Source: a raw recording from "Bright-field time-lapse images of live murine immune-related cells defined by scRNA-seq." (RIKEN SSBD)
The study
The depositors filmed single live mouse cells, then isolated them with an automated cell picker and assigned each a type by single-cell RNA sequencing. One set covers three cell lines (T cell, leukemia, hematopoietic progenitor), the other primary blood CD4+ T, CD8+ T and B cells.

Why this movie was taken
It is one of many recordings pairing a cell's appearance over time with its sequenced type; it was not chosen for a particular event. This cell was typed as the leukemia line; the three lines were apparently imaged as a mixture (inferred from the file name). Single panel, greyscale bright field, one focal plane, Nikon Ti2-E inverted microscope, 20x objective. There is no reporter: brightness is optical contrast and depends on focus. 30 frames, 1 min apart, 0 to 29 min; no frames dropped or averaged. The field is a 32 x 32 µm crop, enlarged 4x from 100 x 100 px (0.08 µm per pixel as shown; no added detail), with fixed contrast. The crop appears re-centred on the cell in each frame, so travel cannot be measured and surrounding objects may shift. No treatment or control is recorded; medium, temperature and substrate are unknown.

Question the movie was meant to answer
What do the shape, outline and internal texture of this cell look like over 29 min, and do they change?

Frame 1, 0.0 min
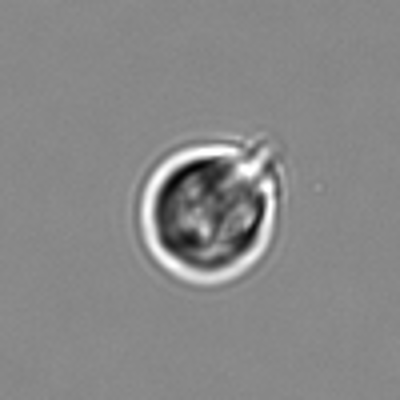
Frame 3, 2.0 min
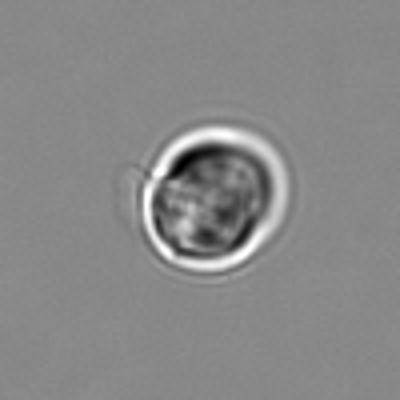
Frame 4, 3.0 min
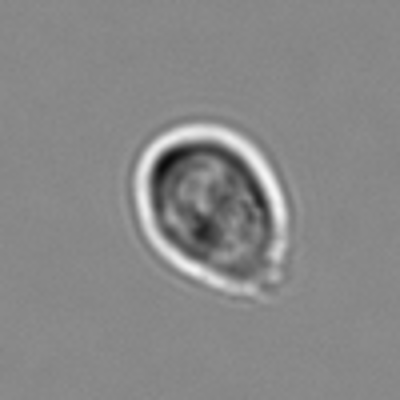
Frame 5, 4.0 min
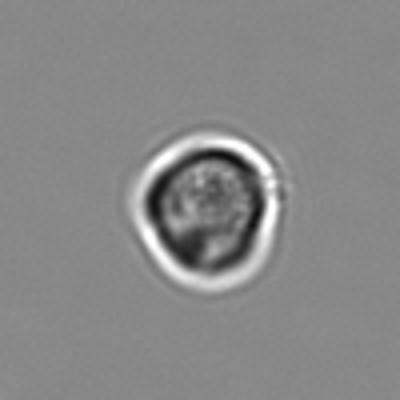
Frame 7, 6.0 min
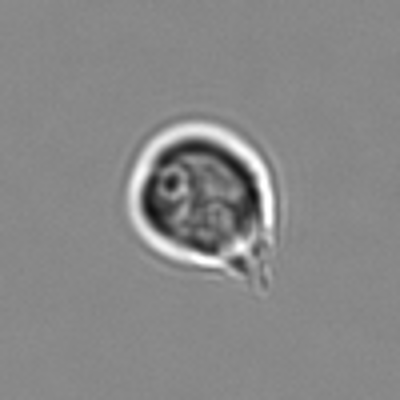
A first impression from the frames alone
The protrusive pole keeps returning to one side of the field, even after full rounding. The notes follow pole swings frame to frame and often explain them by rotation. Across the whole movie, most visible poles, beads and openings fall within one broad half of the field: 0-1, 3-7, 9-10, 13-15, 19-26 and 28-29 min, with 8 and 11 min near its edge. The clear exceptions are 2 min and 16-18 min. The bias survives closed, rounded states at 12 and 27 min. A cell that tumbled freely, or picked a new pole at random, should spread its poles more evenly. Possible explanations are a hidden persistent direction of movement, a lasting attachment or tether on that side, drag from medium flow, or an internal axis that survives rounding. Re-centring removes travel but should not rotate the field. Successive frames are not independent, so this may amount to only a few pole choices.

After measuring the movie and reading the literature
Leukemia cells' protrusions favour one image direction
A leukemia cell that keeps rounding up and pushing out again tends to push toward the lower right of the image, and three other leukemia cells from other plates show the same average direction, so a cause shared by the recordings is more likely than a private memory in this cell, although that cause was not identified.

The cause of this bias could not be tested: the crops hold no beads, dead cells or neighbours, and it is unknown whether the background belongs to dish or camera. The idea that an axis survives rounding rests on only two pole-less frames.

What is seen is simpler. This mouse leukemia cell pushes out a ragged tail or lobe, draws it in, and pushes out again. When frames were shuffled and randomly rotated before scoring, 22 of 26 clear poles fell in one half of the field, centred on the lower right (312 degrees), with the exceptions the first reader named. An automatic outline agrees at 318 degrees. Neighbouring frames are related, so there are only about 10-13 independent choices, and chance in this cell alone is 0.02-0.10.

Cropping is not the cause by rotation: no rotation fitted best in 29 of 29 frame pairs. It did hide travel, which background registration partly restores. The cell moved about 16 um toward 304 degrees. More than half is one 9 um step after a large lobe; no shorter shift competes, yet a second check failed and another fit gave less travel. Net travel is within what random-sign steps give, and the pole does not predict the next step. So whether this cell's pole leads it is not established.

The informative result is comparison. Four of four leukemia cells, each from a different plate, have blinded mean poles between 300 and 313 degrees (p 0.0002, post hoc), though none of the other three is individually significant. The automatic measure agreed in only one of those three. In them the ragged end tends to face travel (p 0.03-0.10 for adjacent steps). The progenitor and T-line cells do not share the pole bias on automatic scoring. Net travel leans the same way in most movies, but only two leukemia cells clearly travel beyond chance, paths turn, and progenitor registration is poor.

A private memory in one cell does not explain a direction shared across plates. A common influence does: tilt, slow flow, a shared gradient or the instrument. A 5% optical asymmetry, dim toward 286 degrees, is uncomfortably close and could help ragged edges show there; I doubt it creates whole lobes, but it is not excluded.

The record has no paper and is silent on direction; searches found none. Minute-scale memory of protrusion side is known in amoeboid cells including neutrophils (PMC7877599). I judge this a modest bias of a known kind, probably with a shared outside or instrumental cause, limited to the four leukemia cells counted.

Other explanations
1. Chance from few pole choices (about 20%). For: random-walk p 0.02-0.10 in this cell; each other leukemia cell non-significant; Fisher over four cells 0.03-0.08. Against: four mean directions within 13 deg.
2. Optical asymmetry making ragged edges easier to see at lower right (about 12%). For: the halo has a lab-frame asymmetry of about 5% (4.7 of 87 grey levels), dimmer toward about 286 deg, close to the pole means, and would be shared by all plates. Against: outlines physically extend; automatic outline gives 318 deg in this cell; poles at 101 deg are plain; travel also points lower right. The asymmetry fit may itself contain leftover pole signal. Not excluded.
3. Cell-intrinsic axis surviving rounding (about 8%). For: 2 of 2 returns after pole-less frames, within 55 and 13 deg. Against: only two events; early swings 50 -> 287 -> 159 -> 303; correlation near zero to 0.2 by lag 3; shared direction across plates is not explained.
4. Tether or tail dragged by flow (about 5%). For: fibres resemble retraction fibres; progenitor bleb (95 deg) lies opposite its apparent drift (293). Against: leukemia poles face net travel.
5. Crop rotation or other handling (under 5%). Against: 0 deg best in 29 of 29 pairs.

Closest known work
Nearest: PMC7877599 (opened at passages). Dictyostelium and other amoeboid cells, with neutrophils among them, remember protrusion side through a ~20 s position memory and a ~2 min polarity memory. Same: protrusion side is non-random and persists for minutes. Differs: fast pseudopod tracking, no mouse leukemia line, no 29-min bias. What is left as new is only that mouse leukemia cells from four plates share a mean pole direction in the image, which may not be biological.
PMC2668753 (opened at passages): Dictyostelium pseudopods without cues; persistence 3.4 min; de novo pseudopods in nearly random directions. Same kind of persistence; differs in organism and duration.
PMC7010256 (opened at passages): human CLL cells polarise spontaneously and polarised cells move farther. Same: leukemia front/rear shape. Differs: passages read do not follow pole angle through rounding.
PMC2808253 (opened at passages): human T leukemia line CCRF-CEM; microtubule loss gives blebbing and poor persistence. Differs: drug and chemokine.
PMC10553818, PMC3310873: not opened, abstracts only.

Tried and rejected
- Halo-brightness pole angle: poor agreement with visible poles.
- Automatic outline pole: usable in the main cell, unreliable in long cells; it disagrees with blinded scoring in 2 of 3 other leukemia movies.
- Global least-squares track: broke the uncertain 13 -> 14 link; sequential track used. An earlier travel comparison mixed the two methods; it was redone with one method.
- Sensitivity of shared travel direction: main cell at 338 instead of 304, p = 0.006; without the progenitor, p = 0.012; only the two clearly travelling leukemia cells, p = 0.037.
- Pole predicting next step in main cell: no effect.
- Shared stage jitter: not found. Debris as flow tracer: uninformative.
- T-line and progenitor poles not scored blinded.

